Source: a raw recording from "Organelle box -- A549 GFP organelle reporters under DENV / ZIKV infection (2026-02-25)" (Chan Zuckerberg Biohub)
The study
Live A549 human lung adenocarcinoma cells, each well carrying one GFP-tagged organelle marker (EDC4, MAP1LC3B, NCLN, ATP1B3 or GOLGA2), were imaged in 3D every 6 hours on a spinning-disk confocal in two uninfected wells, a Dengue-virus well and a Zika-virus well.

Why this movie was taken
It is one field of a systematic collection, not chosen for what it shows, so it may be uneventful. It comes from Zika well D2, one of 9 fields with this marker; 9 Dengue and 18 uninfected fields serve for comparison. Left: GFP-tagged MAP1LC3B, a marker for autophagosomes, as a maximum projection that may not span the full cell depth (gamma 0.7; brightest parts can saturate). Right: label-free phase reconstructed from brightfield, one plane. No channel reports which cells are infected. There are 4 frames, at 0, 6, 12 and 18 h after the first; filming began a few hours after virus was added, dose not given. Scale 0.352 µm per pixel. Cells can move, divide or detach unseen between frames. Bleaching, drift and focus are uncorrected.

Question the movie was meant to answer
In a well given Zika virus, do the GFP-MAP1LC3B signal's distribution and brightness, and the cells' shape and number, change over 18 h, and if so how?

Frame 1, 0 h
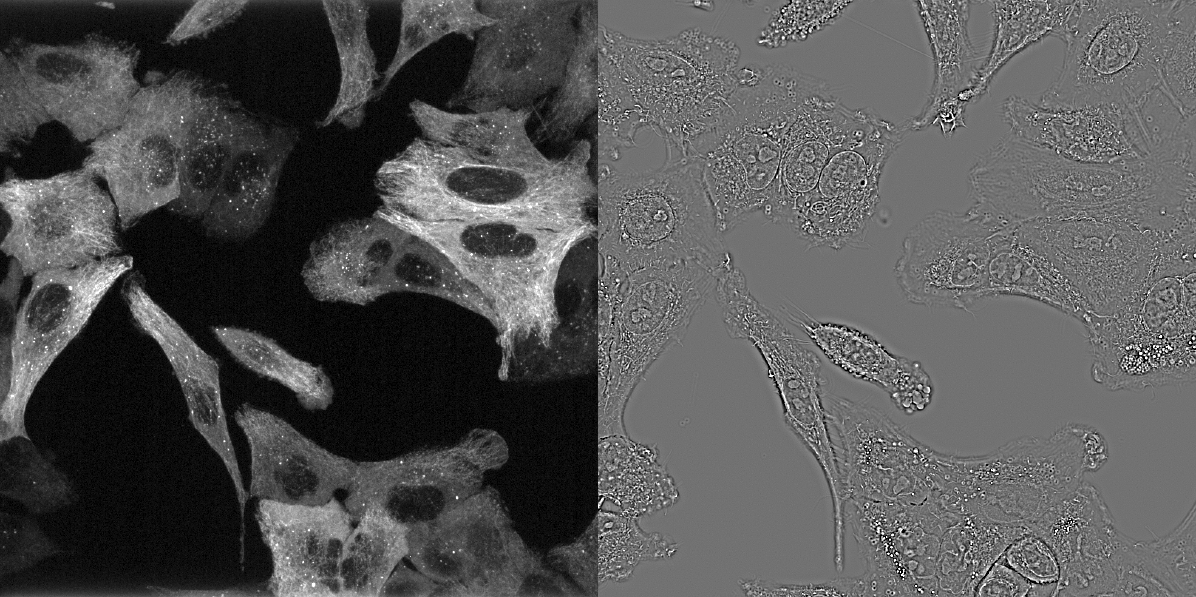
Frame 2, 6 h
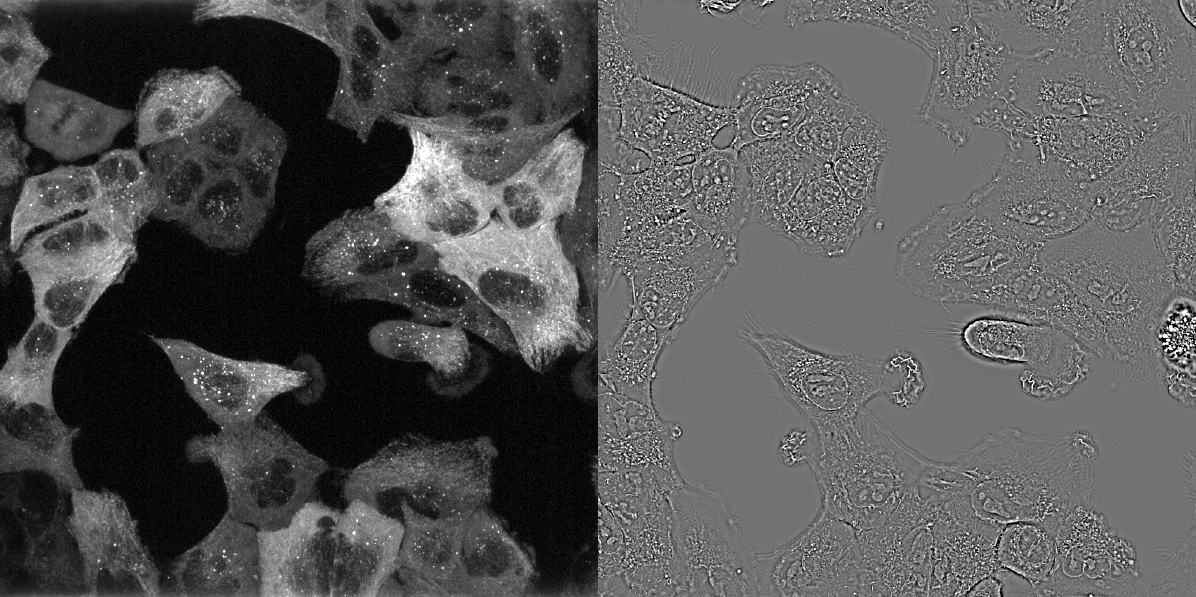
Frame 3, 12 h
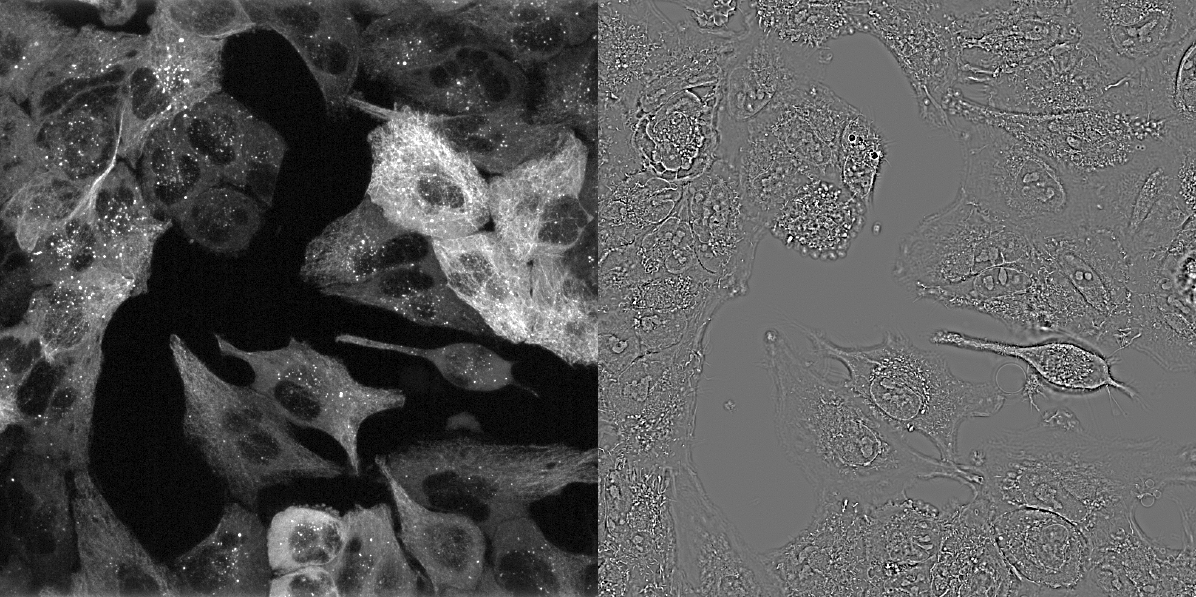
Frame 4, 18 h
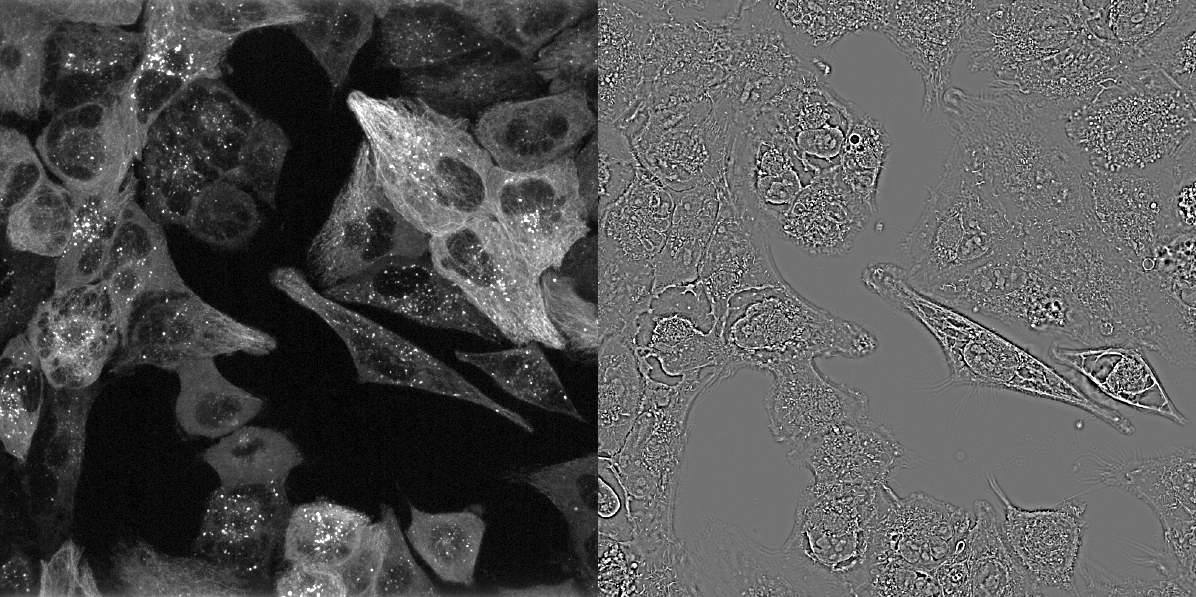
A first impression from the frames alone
LC3B accumulation and vacuolation look uncoupled from cell to cell. Frames: at 12 h the first clearly vacuolated left-hand cell holds fewer bright puncta than some unvacuolated neighbours, and the two changed island cells also have few. By 18 h a foamy left-hand cell has both vacuoles and puncta. The field-wide puncta rise falls between 6 and 12 h, while vacuolation spreads mostly between 12 and 18 h. Inference: these may be two separate responses, one perhaps affecting uninfected neighbours through secreted signals or crowding, or two stages of infection reached at different times. Mapping which cell does which could separate them.

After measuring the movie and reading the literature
LC3 dots do not tell which cells vacuolate
In one well of lung cells given Zika virus, cells that grew large clear bubbles had not clearly carried more or fewer autophagy-marker dots than their neighbours, either when the bubbles were visible or, in a few followed cells, six hours before.

What could not be tested comes first. No channel reports infection, all Zika fields share one well, scoring was unblinded, and only three of nine Zika fields were opened. Cause and mechanism are untested.

Vacuolation is plainly visible: large clear compartments that exclude GFP-LC3B and crowd the cytoplasm around the nucleus, in 7 of 22 scored cells in the main field at 18 h (5 without doubtful cases). Neither uninfected field shows them. A Dengue field does.

The first reader's examples hold in part. The first vacuolated cell has fewer bright dots than three of four neighbours, but not after scaling to its dimmer GFP. The two changed island cells have few dots but no clear vacuoles at 12 h. The foamy cell has both. The proposed stagger in time is seen in raw counts of this field and not in two others.

The central claim, that dots and vacuoles look uncoupled, survives two tests. At 18 h, 12 vacuolated and 29 other cells in two fields do not differ detectably (AUC 0.46 to 0.59, p above 0.3). Looking back to 12 h, 6 units that later vacuolate and 6 that do not also overlap (p=0.18 raw, 0.82 scaled). One cell had no bright dots before vacuolating; another fell from 20 to 4 as vacuoles filled it. An island pair gained dots before its vacuoles, but had been equally rich, on the scaled measure, at 0 h. These are small numbers: only about a two-fold snapshot difference would have been found reliably, and the prediction test is weaker still.

The projection could contribute. It may miss dots in rounded cells, bright reporter cells give more raw dots, and phase shows one plane; two cells ringed at 12 h look less vacuolated at 18 h. Field averages are also weak evidence: dot density rises in Zika and Dengue and not in the uninfected fields, yet one uninfected field ends above one Zika field.

I therefore read this as two distinct organelle changes in asynchronously infected cells, about 55% likely, with diluted coupling the main rival. Separate responses, infection stages and effects on uninfected neighbours cannot be told apart.

Zika-raised LC3 dots and ER-derived vacuoles are known. The nearest opened result is strong vacuolation in Zika-infected myoblasts without electron-microscopic signs of autophagy. What is left is a small live-cell comparison in A549. The original vacuolation paper could not be opened.

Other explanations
1. Measurement dilutes a real link. Reporter level varies several-fold, vacuolated cells are dimmer (median 0.088 vs 0.139, p=0.03), the projection may miss dots, phase is one plane. For: raw and scaled counts reverse the key comparison; two cells with a ring at 12 h look less vacuolated at 18 h, so focus plane or reversal can mislabel cells. Against: one cell loses nearly all dots while its outline stays visible. About 30%.
2. Dots in uninfected neighbours through secreted signals. No test is possible; unvacuolated is not uninfected. Several followed cells have both features. About 7%.
3. Crowding, medium exhaustion or imaging stress. Against: uninfected trends are flat or falling. About 6%.
4. Focus alone. Sharpness rises in all Zika fields and in Dengue; it could inflate dot trends but not make vacuoles. About 2%.

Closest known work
Nearest opened: PMC7508361 (passages): Zika-infected myoblasts vacuolate strongly, with no alterations commonly associated with apoptosis or autophagy by electron microscopy at 48 h. Same: vacuolation dissociated from autophagy signs. Differs: other cell type, fixed, infected cultures, no live LC3. Left as new: per-cell comparison in live A549, without an infection readout.
PMC5977252 (opened, passages): Zika raises the share of HUVECs with LC3 dots. Same: LC3 response. Differs: no vacuole comparison found.
PMC6971992 (opened, passages): review of ER-derived vacuoles and paraptosis-like death in Zika infection, and of Zika blocking reticulophagy. Same: vacuolation. Differs: no per-cell LC3 data in passages read.
PMC5470047 (Monel 2017): tried, not in the open collection, so whether it compared LC3 with vacuoles is unchecked.
PMC9596533 (opened, passages): tandem LC3 in astrocytes with other flaviviruses; autophagy rises. No vacuolation passage found.
PMC8265652 (opened, no matching passage): unfolded protein response in Zika-infected A549.
PMC8540618 (abstract only): Dengue proteins with LC3 in lung and liver cancer cells.

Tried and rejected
My first-draft idea that dots accumulate before vacuoles and predict them: rejected. It rested on two island cells; they already had a high scaled density at 0 h, and 6 vs 6 followed units show no prediction.
The 6-12 h versus 12-18 h stagger: not seen in 2 other Zika fields.
Counting the two changed island cells as vacuolated at 12 h: rejected.
Zika-specific dot rise: not claimed; the Dengue field also rises (26.6 to 31.1), and raw bright density in the main field rises little (36.4 to 37.1).
Caveats: one unblinded scorer, hand outlines, cells chosen for clear borders, outlines changing between frames, identities by position over 6 h.

